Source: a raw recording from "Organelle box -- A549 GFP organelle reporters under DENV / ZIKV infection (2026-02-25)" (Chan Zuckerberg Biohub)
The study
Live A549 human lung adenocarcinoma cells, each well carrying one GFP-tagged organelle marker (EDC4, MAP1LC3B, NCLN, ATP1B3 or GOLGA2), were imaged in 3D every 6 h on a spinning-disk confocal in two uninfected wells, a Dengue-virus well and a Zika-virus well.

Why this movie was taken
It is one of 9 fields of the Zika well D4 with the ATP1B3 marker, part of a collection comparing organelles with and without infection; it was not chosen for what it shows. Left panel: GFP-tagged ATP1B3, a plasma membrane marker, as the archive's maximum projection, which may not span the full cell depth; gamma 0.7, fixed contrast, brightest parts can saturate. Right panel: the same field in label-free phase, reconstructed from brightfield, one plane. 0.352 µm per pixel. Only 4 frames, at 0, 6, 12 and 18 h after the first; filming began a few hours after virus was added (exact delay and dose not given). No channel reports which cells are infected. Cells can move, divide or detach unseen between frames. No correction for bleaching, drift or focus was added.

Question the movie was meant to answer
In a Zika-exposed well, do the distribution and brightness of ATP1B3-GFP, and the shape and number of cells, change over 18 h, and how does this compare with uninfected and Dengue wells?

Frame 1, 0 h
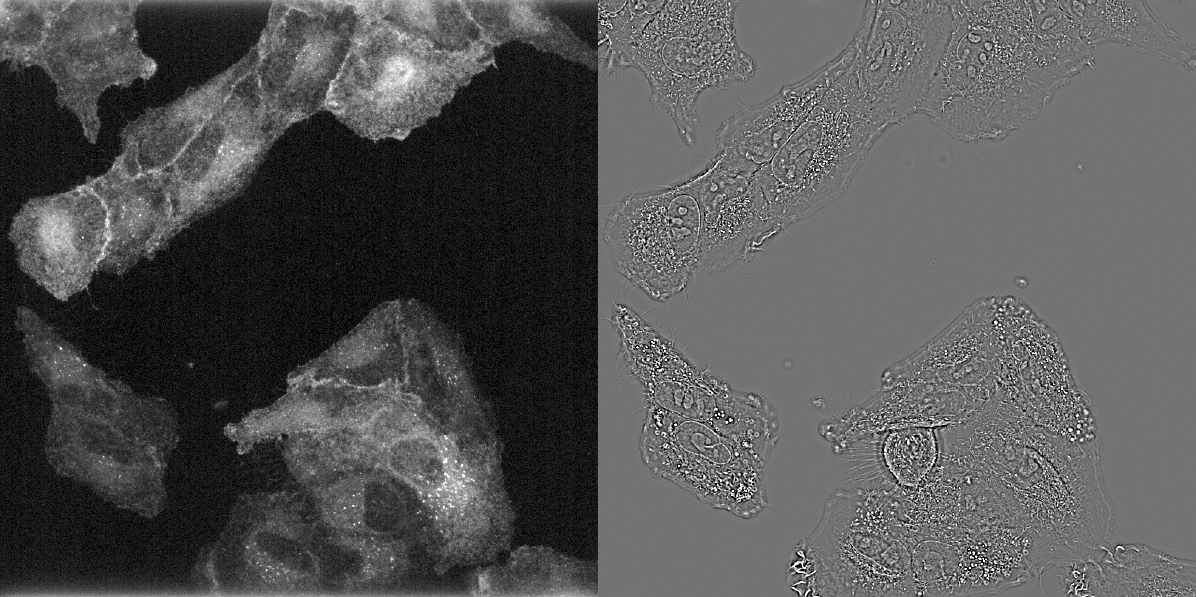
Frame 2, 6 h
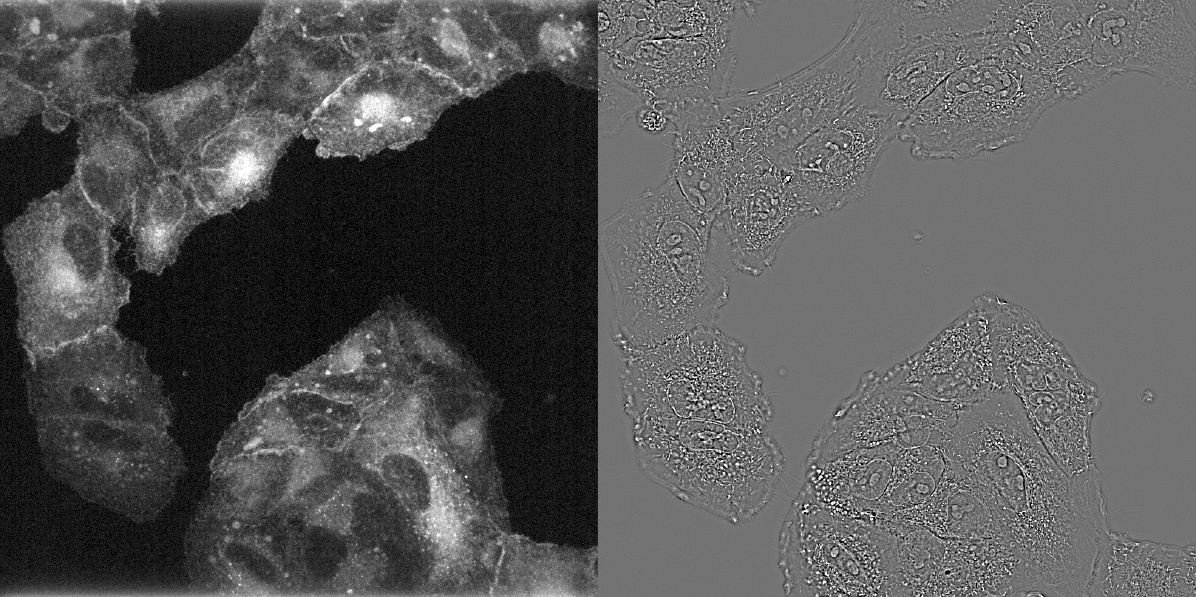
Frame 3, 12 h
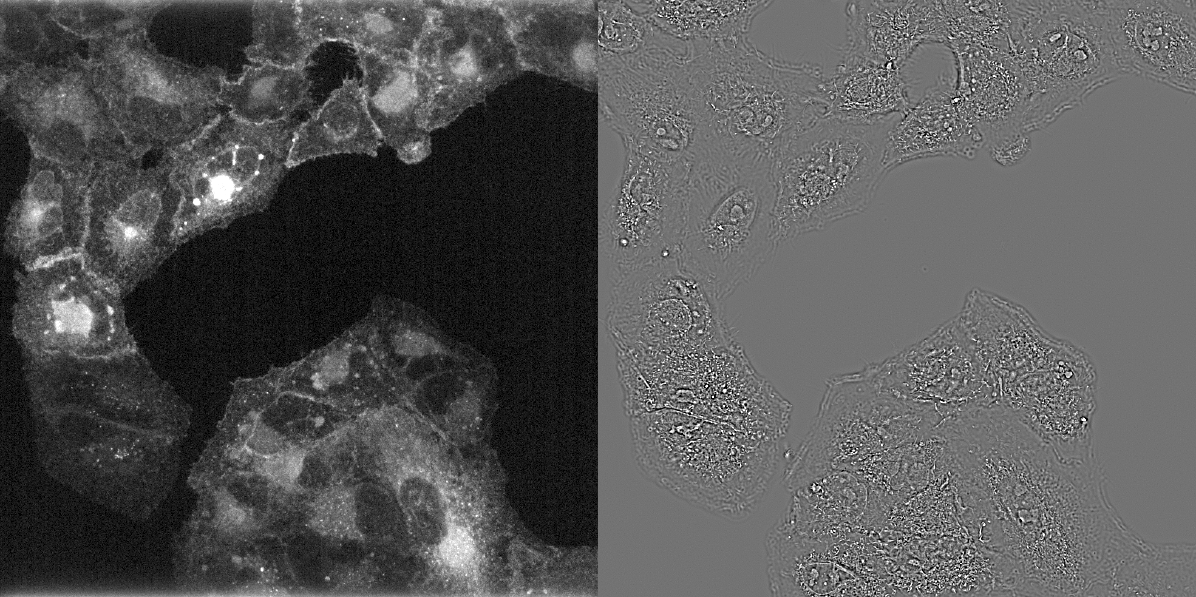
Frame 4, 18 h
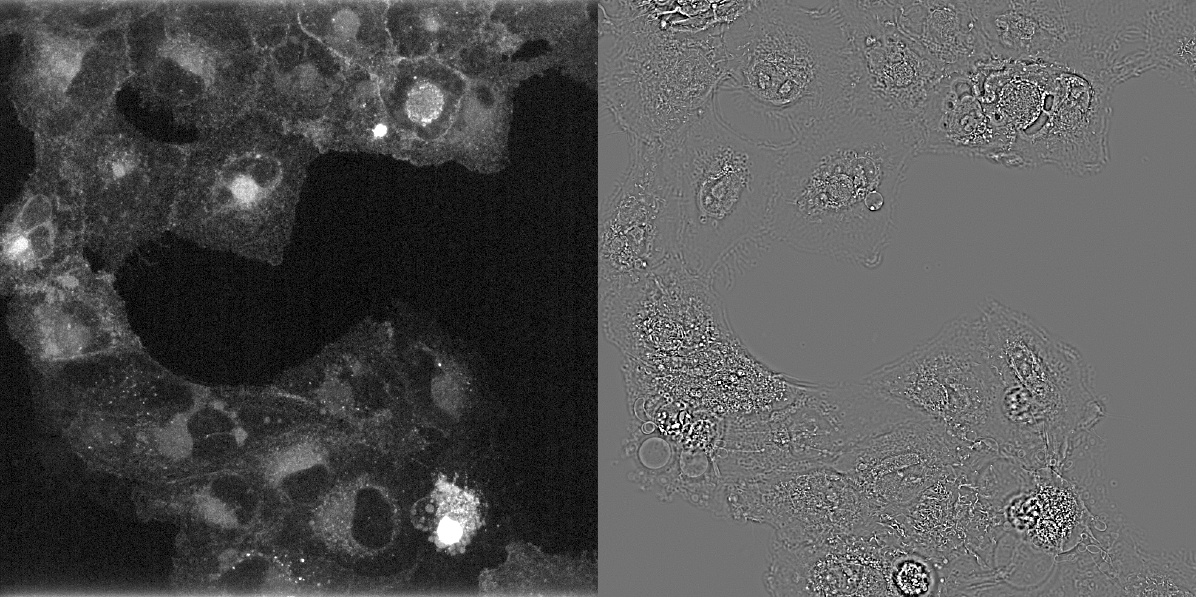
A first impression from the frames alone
Compact ATP1B3 masses shrink, dim or disperse within 6 h in some cells while another brightens. Seen: the middle-strand mass loses most satellites and dims, the angular mass is replaced by haze, and the small mass in the neighbouring strand cell also appears weaker. A left-edge cell gains a bright mass over the same interval. Opposite changes in one frame argue against bleaching or a global focus shift as the only cause. Inference: the compartment is dynamic, through ER-phagy, degradation, delayed export, or loss of new synthesis while older protein is cleared. A fall in synthesis fits the falling total signal.

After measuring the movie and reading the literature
Membrane-protein clumps dim, and sometimes return, in virus-exposed cells
In lung cells exposed to Zika virus, clumps of a cell-surface protein beside the nucleus faded within six hours in three of four cells examined and brightened in the fourth, while in two of seven cells followed over 12 hours a clump faded strongly and then came back very bright.

ATP1B3 is a sodium-pump beta subunit that normally reaches the cell surface. In this Zika-exposed well some of the tagged protein collects in compact bodies against the nucleus. Do they really fade between 12 and 18 h?

The decisive tests, z-stacks and inhibitors, cannot be run here. In the projected images the observation holds: 3 of 4 named bodies fade, to 0.73, 0.48 and 0.29 of their excess over cytoplasm, and 1 of 4 rises to 1.34. Six uninfected perinuclear hazes moved between 0.66 and 1.50, so only the neighbour and angular falls exceed ordinary variation. The strand body was saturated at 12 h, so its loss is underestimated, but its cytoplasm fell even more and its contrast rose from 5.3 to 7.1. The bodies barely shrink; only the angular one disperses.

Bleaching is unlikely: bodies change in opposite directions and uninfected fields fall less. Plain defocus is insufficient: GFP edges stay as sharp, the junction below the angular cell stays narrow, and heavy blurring leaves twice the observed signal. A body leaving the projected depth remains possible and could have produced some or all of this.

Seven Zika masses could be followed from 6 to 18 h. Two, one each in ZIKV_5 and ZIKV_1, fade to 0.34 and 0.26 at 12 h and return at least 4.4- and 3.6-fold at 18 h. One dips weakly, one falls steadily, one never fades, and the two in the main movie hold or rise and then fall. Return is therefore a minority event, in one well, in cells picked by eye. Total signal around the returning bodies rises little, which fits gathering of existing protein (inference). Vacuoles beside the ZIKV_1 body suggest that cell may be dying. Two Dengue masses dim to 0.61, in step with their cytoplasm, so they do not show selective loss.

In phase the bodies match a rounded, textured zone indenting the nucleus, the expected look of flavivirus-remodelled ER. That identity is inferred; no channel marks virus or ER. Published live imaging shows ER clusters merging into one perinuclear compartment while smaller ones disappear, which accounts for satellite loss. I did not find fading or return of a host surface protein in such a compartment, in ten searches.

So change in the projected signal is seen. ER-phagy, degradation, delayed export and lost synthesis are untested. Clearance alone does not explain the two returning cells, but it remains open for the others. Unsaturated z-stacks every few minutes with an ER marker would decide.

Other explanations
1. Projection: a maximum projection that may not span the cell can lose a mass that moves out of depth, and reports peak, not amount. It could have produced part or all of the fading and return; 30%. For: the phase plane looks defocused in main frame 4. Against: GFP edge sharpness is unchanged (main 0.290 to 0.280; ZIKV_1 0.313 to 0.307; ZIKV_5 0.276 to 0.285 at the fading steps; this measure was not validated on a blurred case); the junction under the angular cell stays narrow; blurring frame 3 by 12 px leaves 0.489 against 0.233 observed. These exclude plain defocus, not axial loss.
2. Degradation, ER-phagy or synthesis loss as sole cause, 12%. For: the whole infected field dims, and most masses show no return. Against: 2 of 7 return.
3. Bleaching or illumination, under 3%: masses change in opposite directions, and uninfected fields fall less.
4. Misidentified cells: under 5% for strand and angular, about 15% for the neighbour; the ZIKV_1 and ZIKV_5 matches rest on nuclear shape over 6 h gaps.
5. Late bright granular masses are death-related condensation or autofluorescence, perhaps 30% for the two returning cells: clear vacuoles lie beside the ZIKV_1 mass in phase, and the ZIKV_5 mass is granular when it returns.

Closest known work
PMC10754076 (opened, passages read) is nearest: live imaging of an ER marker in Zika-infected cells shows ER clusters growing, merging and converging near the nucleus, with most small compartments disappearing. Same: satellites, a perinuclear mass, satellite loss over hours. Differs: ER marker, not ATP1B3; total compartment area increases; fading or return of the main mass is not in the passages read. Left as new: hours-scale loss, and in 2 of 7 cells return, of a host surface-protein signal in the central body.
PMC13517270 (opened, passages read): Zika compartment as an ER toroid beside the nucleus, NS3 sufficient; no cargo time-course in the passages read.
PMC7363852 (opened, passages read): Na/K-ATPase inhibitors block Zika; nothing on ATP1B3 location in the passages read.
PMC7708840 (abstract only): dense central ER matrix in Zika infection.
PMC7073107 (abstract only): Na,K-ATPase beta retained in ER of alveolar epithelial cells under hypercapnia; no virus.

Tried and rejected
An automatic compact-mass detector did not separate infected from uninfected fields (uninfected2 gave 14 hits at 12 h); it picks isolated cells and ordinary haze, so was not used. The absolute-threshold satellite count also failed, because it tracks cell brightness; only the count relative to local signal separated wells, and even that overlaps at 0 h (16-42 in all). Phase fine/coarse ratio was ambiguous: main frame 4 is 1.70, but uninfected1 frame 2 is 1.64. Plain GFP defocus as sole cause was rejected. 'Fade then return' as the general rule was rejected: 2 of 7 strongly, 1 weakly. Searches for Zika vacuolating death and ER-phagy gave nothing closer.

